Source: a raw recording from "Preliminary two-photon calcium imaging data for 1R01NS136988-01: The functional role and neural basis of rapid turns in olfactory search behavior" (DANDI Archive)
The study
In the Drosophila central complex, GLNO neurons relay self-motion information through the paired noduli to the EPG compass neurons, which track heading. The authors image GLNO neurons in tethered flying flies during mechanical or visual stimulation simulating rotation at different speeds, to ask how mechanosensation contributes to estimating self-rotation during rapid flight turns (saccades).

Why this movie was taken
It is one of many sessions across flies, not chosen for its content and possibly uneventful. Female sub-10, 3 days old, mechanosensory session; UAS-GCaMP7f;UAS-tdTomato x Gal4-R76E11. The two noduli lie one above the other; which is the fly's left is not stated. Left panel: GCaMP7f, brighter with calcium. Right panel: tdTomato, activity-independent reference, same field. The file's channel labels appear swapped, so channels were assigned from their dynamics. Clip 0 to 59.67 s, 157 frames about 0.38 s apart, each averaging 6 raw frames (392-1333 of 2275), so faster changes are blurred. Background subtracted, smoothed, enlarged 4x, fixed contrast per panel; motion and bleaching uncorrected. Stimulus times, wing movements and scale are not available.

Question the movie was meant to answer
Does GLNO calcium signal in each nodulus change during mechanosensory stimulation in flight, and how do the two noduli compare, relative to the tdTomato reference?

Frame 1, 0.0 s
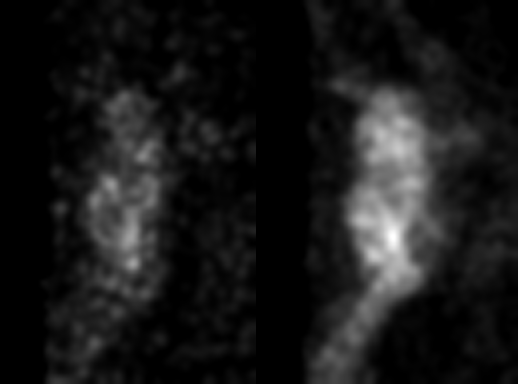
GLNO neurons carry self-motion information into the noduli, a pair of small central complex neuropils. From other work, they have mainly input arbors in the gall and lateral accessory lobe, send boutons to the nodulus of their own side (PMC6283239) and provide input to PEN neurons there (PMC9477501). PEN neurons in turn shift the EPG activity bump as the fly turns, so opposite changes in the two noduli could signal turn direction. The experiment asks whether mechanosensory input during rotation-like stimulation contributes to this signal.

The tdTomato-filled GLNO arbors pack two adjoining noduli, one above the other. A thick bundle of neurites joins the lower one, probably the tract carrying GLNO axons in, while fainter processes leave the upper end.

Both noduli now appear to be at fairly low calcium. GCaMP7f is dim and grainy, though the arbors still stand out from the surrounding neuropil, and it is roughly a third stronger in the lower nodulus. tdTomato is less than a tenth stronger there, so labelling or focus probably explains only part of that bias; the lower cells may be slightly more active, or still clearing calcium from an earlier bout. Whether this is a true resting level is unknown, since the stimulus timing is unavailable.

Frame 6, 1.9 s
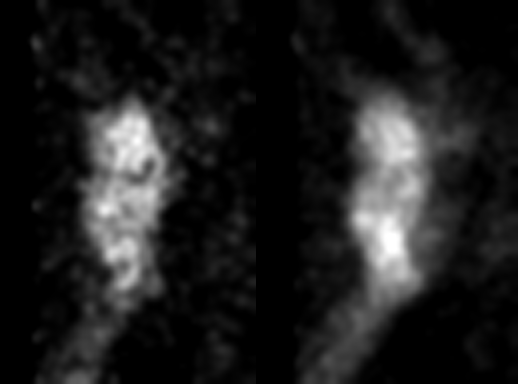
GLNO calcium has just risen sharply in both noduli. GCaMP7f stayed dim and grainy until about 1.5 s, then brightened through both arbors within a single averaged frame, while tdTomato changed little in strength or shape. Movement or a focus shift therefore cannot easily explain the jump, which probably reflects a burst of GLNO activity opening voltage-gated calcium channels in the terminals. A rise within about 0.4 s suits a fast indicator, though averaging hides its true onset.

The upper nodulus gained at least as much as the lower and now has the broadest bright patch, so the earlier bias toward the lower one has gone. The bundle brightened far less, placing the signal mainly in the terminal arbors.

A shared increase is not the opposite-sign pattern expected of a pure turn signal. It could reflect mechanosensory drive reaching both sides, or flight or arousal state; without stimulus and wing records, these cannot be separated.

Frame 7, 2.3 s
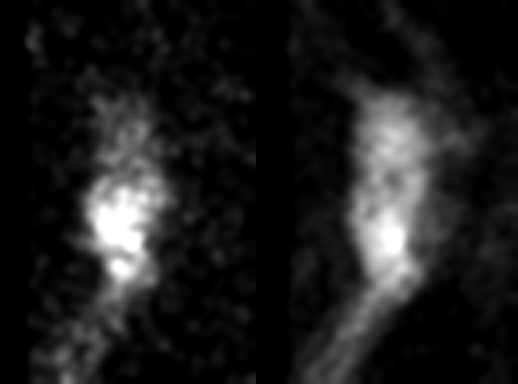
GLNO calcium has now split between the two noduli: it has risen further in the lower one while collapsing in the upper. GCaMP7f saturates the display across much of the lower arbor, whereas the upper nodulus has fallen back to a dim, grainy level, all within about 0.4 s. tdTomato also dims somewhat in the upper nodulus and the bundle looks sharper, so a small focus shift may contribute, but the reference changes far less and does not brighten to match the lower nodulus.

This opposite-sign change is what a directional rotation signal should look like, so a sustained, shared arousal or flight-state increase now looks less likely. Probably, GLNO cells supplying the lower nodulus are being driven while those supplying the upper lose excitation or are inhibited; such a rapid fall suggests their calcium entry stopped abruptly. The earlier joint rise could be two opposite phases blurred by averaging. Without stimulus or wing records, turn direction and mechanosensory cause remain unknown.

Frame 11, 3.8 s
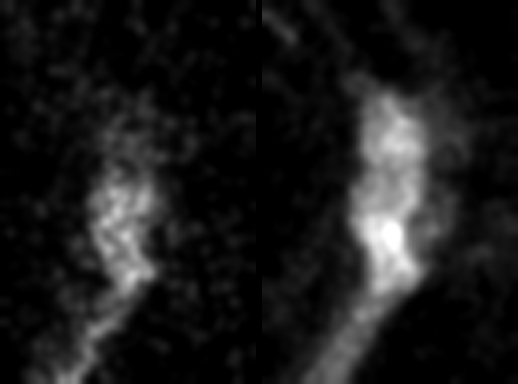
GLNO calcium in the lower nodulus is now subsiding, although the imbalance between the two noduli has not yet ended. GCaMP7f there shrinks from a saturated mass to scattered bright patches, holds fairly steady until about 3.4 s, then drops to a moderate mesh by 3.8 s. tdTomato in the same arbor stays strong, so the drop is probably real calcium clearance, not loss of focus.

The high level lasts more than 1 s, whereas the upper nodulus lost most of its signal within one averaged frame. GCaMP7f in other fly neurons falls by half in about 0.3 s (PMC10060165), so the upper cells' calcium probably fell about as fast as the indicator can follow. The lower cells probably kept firing through this period before input weakened, while pumps and exchangers cleared their calcium. Saturation hides the true peak and early decay.

The upper nodulus stays dim throughout and does not rebound; it even sinks slightly below its starting level. The lower one is still more than twice as bright as the upper, well beyond the starting bias, consistent with a one-sided drive that is fading but not over. Whether a stimulus stopped or the cells are adapting is unknown.

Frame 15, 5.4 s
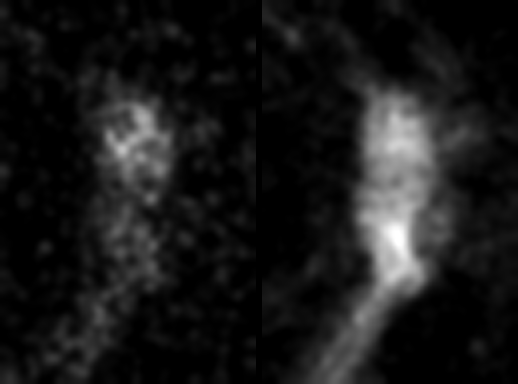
GLNO calcium has now switched sides: as the lower nodulus finishes its decline, calcium rises in the upper one alone. The lower nodulus keeps losing GCaMP7f signal, retaining a few bright strands near the bundle entry at 4.2 s and fading to dim grain by 5.0 s. The upper arbor then lights up as a mesh within one averaged frame, while the lower stays dim. tdTomato remains strong in both and is still brightest in the lower, so focus or labelling cannot explain the reversal.

Each nodulus can therefore be active alone, as expected if opposite rotations drive opposite GLNO cells. The lower side reaches its quiet level only about one averaged frame before the upper rises, so there is hardly a pause. A reversed stimulus or the fly's own counter-turn could excite the upper cells afresh, but they could also rebound once inhibition from the other side is lifted.

GCaMP7f in the bundle faded along with the lower nodulus and did not recover with the upper, so this bundle probably carries mainly axons serving the lower side.

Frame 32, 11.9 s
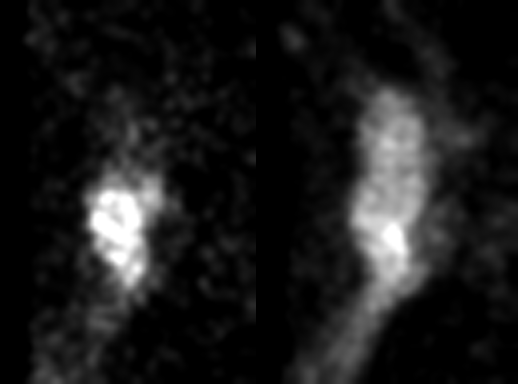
GLNO activity alternates between the noduli again, with the upper one active first and the lower one then surging. GCaMP7f in the upper arbor fades to grain by 6.5 s, then surges within one averaged frame at 6.9 s and saturates in patches at 7.3 s, its strongest level so far. It falls by 8.0 s, brightens again at 8.4 s and subsides by 9.2 s. Both noduli are then quiet for about 2 s, before the lower one starts to rise at 11.5 s and saturates by 11.9 s while the upper stays dim.

tdTomato shows slight shifts and small gains in whichever nodulus is active, far too small to explain either surge. Some of that gain may be GCaMP7f light leaking into the reference. Repeated one-sided activation strengthens the case for a directional signal, with separate bouts of excitation reaching opposite GLNO cells. The strongest upper bout nearly matches the strongest lower ones, so neither side clearly dominates. The upper cells also fire in separate bouts without a lower bout between them, so strict alternation is not required.

The bundle has barely brightened at the first moment of the lower surge, so its axons either admit little calcium or lag behind the terminals.

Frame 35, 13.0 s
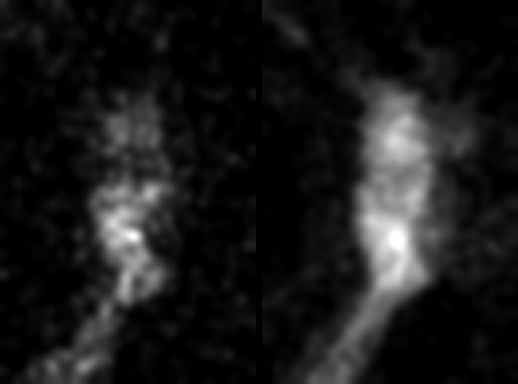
GLNO calcium in the lower nodulus is subsiding from its second surge, again gradually rather than all at once. GCaMP7f shrinks from a saturated mass at 11.9 s to separate bright strands by 12.6 s and a moderate mesh by 13.0 s, while tdTomato there stays strong, so loss of focus cannot explain the decline. A similar gradual decay followed the first surge, which suggests that these cells' drive tapers off while pumps and exchangers clear calcium. Slow clearance after a large calcium load could look much the same, and saturation hides how steep the early fall was.

The upper nodulus shows only a faint mesh at 13.0 s, so this is not yet convincing activation.

The bundle brightens in GCaMP7f one averaged frame after the surge and stays raised as the terminals fade. Its tdTomato outline also sharpens, but gains much less in brightness, so focus explains only part of this. Axonal calcium therefore probably rises with the lower bout, lagging the terminals, which again links the bundle to the lower side.

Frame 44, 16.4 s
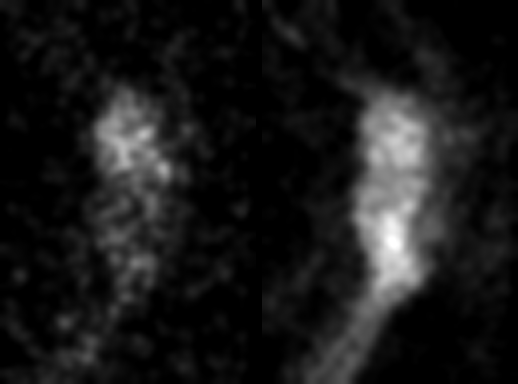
GLNO cells supplying the upper nodulus have just become strongly active, after a brief weaker rise and then a lull of about 1.5 s on both sides. As the lower nodulus finished its decline, GCaMP7f in the upper arbor grew from the faint mesh at 13.0 s to a moderate one at 13.4 s, with little tdTomato change, then sank back by about 14.5 s. Both noduli stayed dim until 16.4 s, when the upper arbor brightened within one averaged frame. tdTomato there gains far less, so the rise is probably calcium entry rather than movement.

The two upper rises may have different causes. The small one, arriving as the lower side fades, could be rebound from inhibition or a brief reversal of input. The strong one follows a real lull, so these cells probably received new excitation. During the lower surge the upper nodulus had also dipped below the level it shows in this lull, without a matching tdTomato loss, so its cells may have been inhibited or lost background drive.

Bundle GCaMP7f has faded since 13.0 s while its tdTomato outline remains clear. Some of that earlier signal was therefore probably axonal calcium, and its failure to return now modestly favours a lower-side link.

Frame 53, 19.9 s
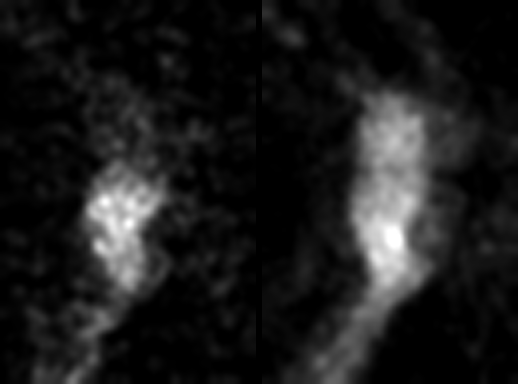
GLNO activity has passed from the upper nodulus back to the lower one, completing another alternation. GCaMP7f in the upper arbor stayed raised, with some fluctuation, from 16.4 to 18.4 s, so these cells probably received roughly 2 s of continuing drive. It then faded to a faint mesh by 19.1 s, faster than the lower side's earlier declines and compatible with input ending and calcium being cleared. By 19.9 s the lower arbor had surged while the upper dimmed further. tdTomato kept nearly the same form, with no gain in the lower arbor to match.

The handover now takes under about 0.8 s, less than the roughly 2 s lulls before the last two strong bouts, so the pause is not a fixed property of the circuit. Changing input, such as a quicker reversal of rotation, could set it, but rebound from inhibition is harder to dismiss here.

GCaMP7f also returns in the bundle without a comparable tdTomato gain, strengthening its link to the lower side and suggesting that its axons admit calcium during some surges.

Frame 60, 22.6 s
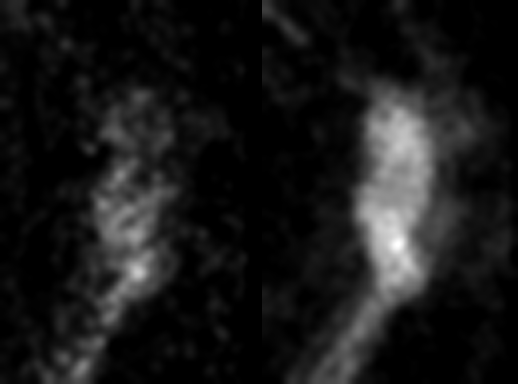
GLNO cells serving the lower nodulus have fired in two successive bouts and are now falling quiet. GCaMP7f there thinned to separate strands by 20.7 s, surged to its strongest level of this interval by 21.4 s, then faded to a moderate mesh by 22.6 s. tdTomato shows no matching rise and fall, so these cells probably received renewed excitation.

The upper nodulus did not activate between the bouts, so strict alternation is not built into the circuit. A fixed push-pull rhythm, or rebound after opposite-side activity, cannot explain this second surge; changing input, such as repeated rotation in one direction, fits better. The faint upper mesh at 22.6 s accompanies slightly stronger tdTomato there, so it is not yet convincing activation.

Calcium lingers in the bundle and near its entry while the terminals fade, as after the second surge. Thicker neurites may clear calcium more slowly, although a small focus shift could contribute at 22.6 s.

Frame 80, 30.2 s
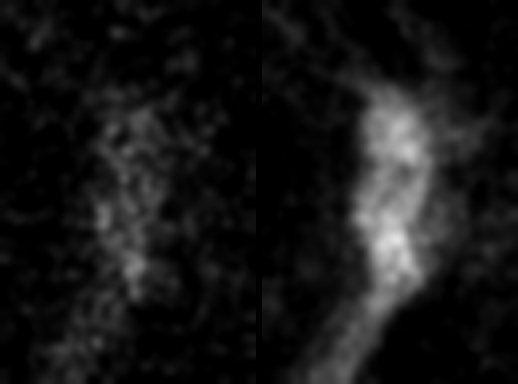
GLNO activity swaps sides once more in weaker bouts, with quiet stretches before and after. As the lower nodulus fades, GCaMP7f in the upper one rises briefly at 23.0 s, and both are a dim mesh by 25.2 s; the calcium lingering in the bundle at 22.6 s has also partly cleared. After about 2 s of quiet, a patch in the lower arbor at 26.4 s grows into a clear one-sided bout at 26.8 to 27.2 s, weaker than the surges near 20 s, while the upper dims. At 27.5 s the balance changes within one averaged frame: the lower drops and the upper shows a modest mesh, which fades over the next 2 s. tdTomato stays steady in both, so these are probably real calcium changes.

The upper nodulus falls below its quiet level during the lower bout and overshoots it as the bout ends, as it did at 13.4 and 23.0 s. That sequence suggests release from inhibition, or a stimulus or turn that reverses about a second after it begins.

Both noduli are again quiet for about 2 s up to 30.2 s. A regular self-sustaining oscillation looks unlikely, because bouts vary in strength and spacing. The similar dimness of both noduli suggests little sideways bias at rest, though noise could hide a small one.

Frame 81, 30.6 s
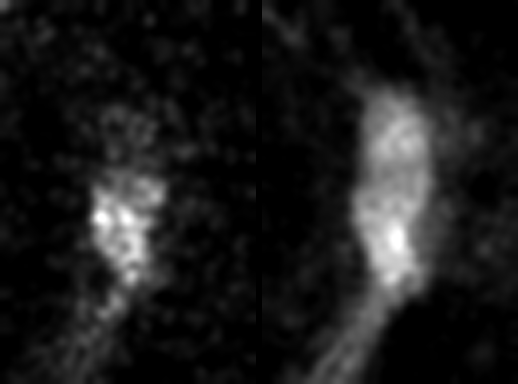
GLNO cells serving the lower nodulus have fired again, abruptly ending a quiet stretch of about 2 s. Within one averaged frame, GCaMP7f rises from a dim mesh to bright patches across the lower arbor. tdTomato brightens mainly at a spot near the bundle entry, so a small shift may add signal there but cannot explain the broad gain. The rise is patchier and less saturated than the strongest surges, either because the drive is weaker or because averaging caught only its beginning.

This is the second lower bout in a row without a strong upper one between them, only the modest upper mesh around 27.5 s. Fresh one-sided excitation therefore fits better than rebound from the opposite side. The upper nodulus dims while its tdTomato does not, so its calcium has probably fallen below the quiet level. Its cells may be inhibited, or may lose a background drive, while the lower ones fire; either would sharpen the difference between the sides.

GCaMP7f also brightens where the bundle enters, but only modestly farther along it, again suggesting that calcium enters mainly at or near the terminals.

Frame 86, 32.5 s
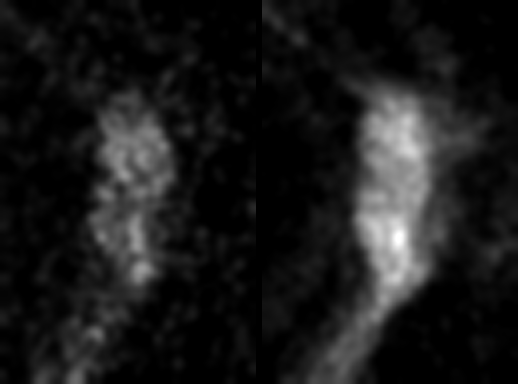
GLNO activity is crossing over from the lower nodulus to the upper one, this time without a lull. GCaMP7f in the lower arbor fills out further at 31.0 s, so the previous frame probably caught the bout's beginning. It then thins over about 1.5 s to a few strands near the bundle entry, as after earlier surges.

The upper arbor stays dim until 31.7 s, shows a faint mesh at 32.1 s and is moderately bright by 32.5 s. tdTomato strengthens slightly there, so focus may add to this modest rise, but it stays strong in the lower arbor while GCaMP7f falls. A real shift in balance is therefore likely. Overlapping decay and rise fit a reversal of directional input, though rebound from inhibition remains possible.

GCaMP7f also spreads farther along the bundle from 31.0 s and persists in patches, without a comparable tdTomato gain. Axonal calcium therefore probably rises too, which weakens the last note's emphasis on the terminals.

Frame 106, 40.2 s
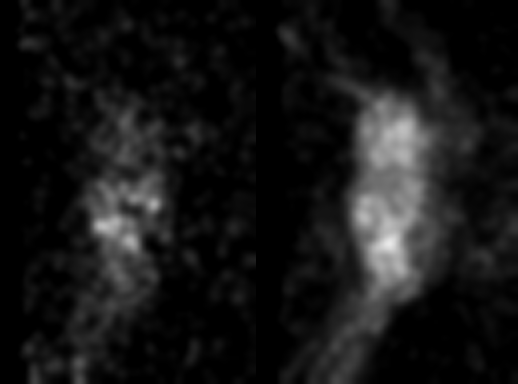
GLNO activity has gone back to alternating: lower, then upper, then lower again, in weaker bouts than the early surges. The modest upper rise at 32.5 s was brief, with GCaMP7f low in both noduli by 33.7 s. The lower arbor is active at 35.2 and 36.3 s, then the upper one takes over by 37.5 s as the lower fades. Both are dim at 39.0 s before the lower brightens again at 40.2 s. tdTomato stays strong in both noduli, supporting real reversals, probably as directional input changes sign.

None of these bouts saturates, so the drive may be weaker, although adaptation, bleaching or missed peaks could contribute. Bundle calcium accompanies the lower bout and weakens during the upper one, again favouring a lower-side link.

At 40.2 s the signal is concentrated in the part of the lower nodulus nearest the upper one, rather than near the bundle entry. A subset of terminals may be active, but tdTomato shows a small shift in position and focus, so this remains a guess.

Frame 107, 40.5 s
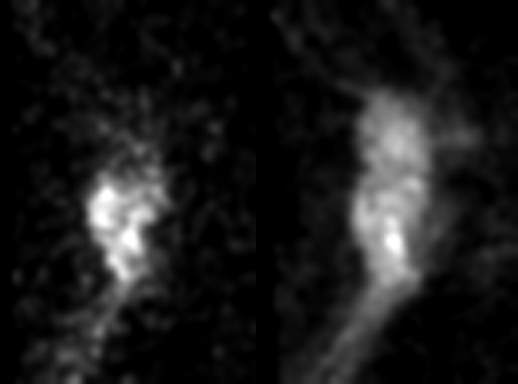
GLNO cells serving the lower nodulus are now strongly active, as the weak bout at 40.2 s builds into a surge within one averaged frame. GCaMP7f saturates in patches and spreads through the arbor to the bundle entry. That spread corrects my guess of a terminal subset near the upper nodulus: the previous frame more likely caught the bout's beginning. tdTomato brightens in a small spot near the entry and shifts slightly, but it shows no gain across the rest of the arbor to match, so calcium entry probably dominates.

This strength after the weaker bouts argues against lasting adaptation or bleaching as their main cause; weaker or briefer directional drive fits better. The signal remains uneven within the arbor, perhaps because terminals differ in calcium entry or focus.

The upper nodulus again sits below its quiet level, by roughly a fifth, although its tdTomato is nearly unchanged. Its calcium is therefore probably lowered while the opposite side fires, through inhibition or loss of background drive. The bundle's GCaMP7f is clearer near the entry, again modestly favouring a lower-side link.

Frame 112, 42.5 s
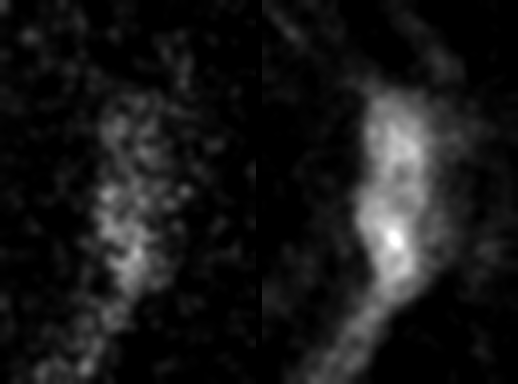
GLNO calcium in the lower nodulus is draining away after the surge, with no strong upper bout taking over. GCaMP7f there loses its saturated patches by 41.3 s and thins to a grainy, moderate mesh by 42.5 s. tdTomato stays strong in the same arbor, so the fall probably reflects weakening drive and calcium clearance rather than lost focus. This roughly 2 s decline again follows a rise that took about one averaged frame, so a fast onset and tapering decay now look typical of this side.

The upper nodulus gains a faint mesh by 41.7 to 42.1 s, which weakens by 42.5 s. Its cells may be recovering from mild inhibition or receiving brief input, but tdTomato also strengthens slightly there, so neither is shown.

Bundle GCaMP7f extends farther along the neurites at 40.9 s and persists in patches as the terminals fade. tdTomato shows no comparable gain, supporting axonal calcium that lags or clears more slowly than in the terminals.

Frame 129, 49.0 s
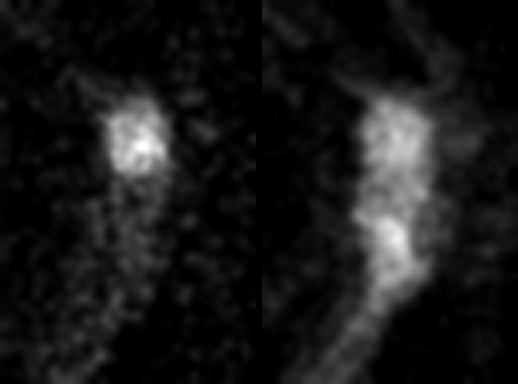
GLNO cells supplying the upper nodulus have produced one of their strongest bouts so far, after a quiet period broken by a modest lower-side one. GCaMP7f was a dim mesh in both noduli by 44.8 s. The lower arbor rose moderately at 45.5 to 45.9 s, both were faintly active at 46.7 s as the upper picked up, and both were dim again at 47.8 s. By 49.0 s the upper arbor nears saturation while the lower stays dim. tdTomato strengthens only slightly there, so calcium entry probably dominates.

The lull of about 1 s makes direct rebound less likely than fresh directional drive. An upper bout this strong, like the one near 7 s, shows that the upper cells can respond about as strongly as the lower ones; input strength probably sets much of the difference between bouts. The signal stops sharply short of the lower arbor, as expected if each group of terminals stays within its own nodulus.

The bundle stays dim, again favouring its lower-side link. A thin process leaving the upper end becomes visible in GCaMP7f and may be the equivalent tract of the active cells, though its tdTomato outline sharpens too, so focus may contribute.

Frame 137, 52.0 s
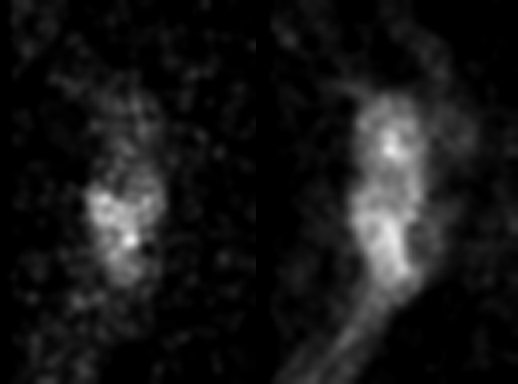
GLNO activity has switched back to the lower nodulus, after the upper bout peaked and drained away. GCaMP7f in the upper arbor saturates in patches at 49.3 s, weakens by 50.1 s and is only a faint mesh by 50.9 s, while tdTomato there stays strong. This decline of about 1.5 s resembles those after lower surges, so tapering decay is not peculiar to the lower side, as I had suggested. In both groups of cells it probably reflects fading drive plus calcium clearance.

Both arbors look faintly raised at 51.6 s, too weakly to count as a shared bout. By 52.0 s the lower one has brightened broadly while the upper dims, even though tdTomato gains a bright spot in the upper; the small shift therefore cannot explain the reversal. The second or so of near-quiet again favours fresh directional drive, though delayed rebound remains possible.

The bundle stays dim and patchy, so any axonal calcium rise has yet to appear with this bout.

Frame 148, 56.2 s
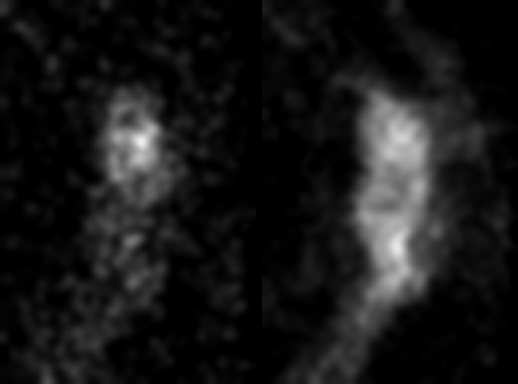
GLNO activity has passed from the lower nodulus to the upper one, after a lower-side bout that lasted about 3 s. GCaMP7f in the lower arbor saturates in patches by 52.8 s, then stays moderately bright through 54.7 s rather than draining steadily. These cells therefore probably received continuing or repeated excitation beyond the initial peak. The signal then drops to a few strands by 55.5 s and dim grain by 56.2 s, while tdTomato there stays strong.

The upper arbor is faint at 55.5 s and clearly active by 56.2 s. Its tdTomato also strengthens somewhat, so focus may add to the rise, but not explain the opposite fall below. With almost no lull, a reversal of directional input and rebound from inhibition both remain possible.

The axonal rise missing at 52.0 s has now appeared: bundle GCaMP7f is clear from 52.8 to 54.3 s, without a comparable tdTomato gain, and fades before the upper bout. This again favours a lower-side link, with axonal calcium lagging the terminals.

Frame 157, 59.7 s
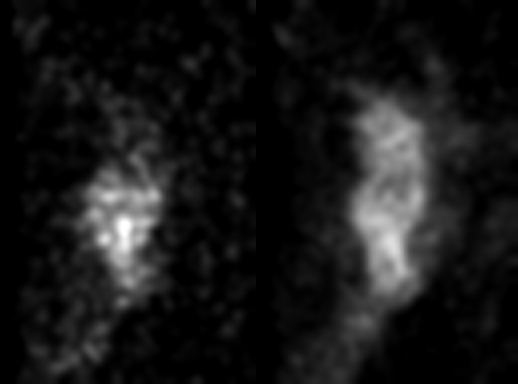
GLNO activity returns to the lower nodulus as the clip ends, after another gap with both sides quiet. GCaMP7f in the upper arbor stays moderate at 56.6 s, fades through 57.4 and 58.1 s, and is dim by 58.5 s, as expected if drive tapers and calcium is cleared. Both arbors remain dim at 58.9 s, then the lower one surges by 59.7 s while its tdTomato softens slightly, so calcium entry, not focus, probably explains the gain. The quiet gap again favours fresh directional excitation over direct rebound.

Distant bundle neurites also brighten although their tdTomato dims, again supporting a lower-side link; the axonal rise therefore need not lag visibly.

Across the minute, GLNO calcium changes repeatedly in each nodulus, mostly on one side at a time and at irregular intervals. The final surge argues against lasting bleaching or adaptation. This fits a turn-direction signal, but without stimulus and wing records, mechanosensory drive cannot be separated from visual input or the fly's own turning.

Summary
GLNO neurons carry self-motion signals into the paired noduli, where, from other work, PEN neurons use them to help shift the EPG compass. Here, both noduli began at low GCaMP7f and rose together at 1.9 s. By 2.3 s only the lower remained strongly active. Activity then moved irregularly between them. The upper led at 5.4, 6.9-8.4, 16.4-18.4, 37.1-37.9, 49.0-50.1 and 56.2-57.0 s. The lower led at 11.9, 19.9-22.2, 26.8-27.2, 30.6-31.7, 35.2-36.0, 40.5-42.1, 52.0-55.1 and 59.7 s, and weakly at 45.5 s. Smaller upper rises followed fading lower bouts at 13.4, 23.0, 27.5, 32.5 and 46.7 s. Quiet gaps lasted up to about 2.5 s. Bouts often rose within one or two averaged frames (0.4-0.8 s). Many then lost half their signal in about 0.6 s, slower than GCaMP7f itself in other fly neurons (about 0.3 s, PMC10060165), probably as drive tapered and calcium was cleared. tdTomato rose only about a tenth with the active nodulus, possibly through GCaMP7f light leaking into it, so movement or focus cannot explain the main reversals. One-sided bouts suit a turn-direction signal; in walking flies, PEN activity flips between noduli with turns (PMC5440168). Strong late bouts argue against lasting adaptation or bleaching as the main influence.

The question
Partly answered. GLNO calcium clearly changes in each nodulus, mostly on one side at a time. The lower surges alone at 11.9, 40.5 and 59.7 s and the upper alone at 5.4, 7.3, 16.4 and 49.0 s, without matching tdTomato changes; at 30.2 s both are dim. Peak upper bouts (7.3, 49.3 s) nearly match the lower ones, though the lower saturated more often, so a true side difference is not established. During lower bouts, upper GCaMP7f falls about a fifth below its level in quiet gaps with tdTomato almost unchanged; the reverse dip is smaller. The noduli therefore probably change in opposite directions, but whether this is inhibition or lost background drive is not shown. Similar alternation appears in another session of this fly, in another fly's mechanosensory session and in a visual-motion session from another fly, so alternation alone does not reveal the cause. Without stimulus times and wing records, the movie cannot show that mechanosensory stimulation caused these changes, confirm flight or assign turn direction.

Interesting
1. Bundle calcium follows the lower nodulus, usually about one averaged frame later, and does not rise with upper bouts. A thin process at the upper end weakly shows the opposite preference. Because GLNO cells project to the nodulus of their own side (PMC6283239), these are probably the two sides' separate tracts. Confidence is fairly high for the bundle and low for the thin process. Tracing single cells could test this.

2. Upper calcium often dips during a lower bout and overshoots as it ends, about 1-2 s after the lower peak (13.4, 23.0, 27.5, 32.5, 46.7 s). Release from inhibition could do this, as could a stimulus or turn that reverses. Yet alternation is not obligatory: the lower fired twice in succession (19.9 and 21.4 s), and strong upper bouts followed real lulls at 16.4 and 49.0 s. Confidence is moderate for the pattern and low for its cause. Aligning bouts to stimulus and wing records, and silencing one side's GLNO cells, would help.

3. Both noduli rose together at 1.9 s before splitting. A brief shared arousal or stimulus-onset drive could precede directional input, or averaging may have merged opposite phases. Confidence is low, because this happened clearly only once. Unaveraged raw frames and repeated stimulus onsets would distinguish these.

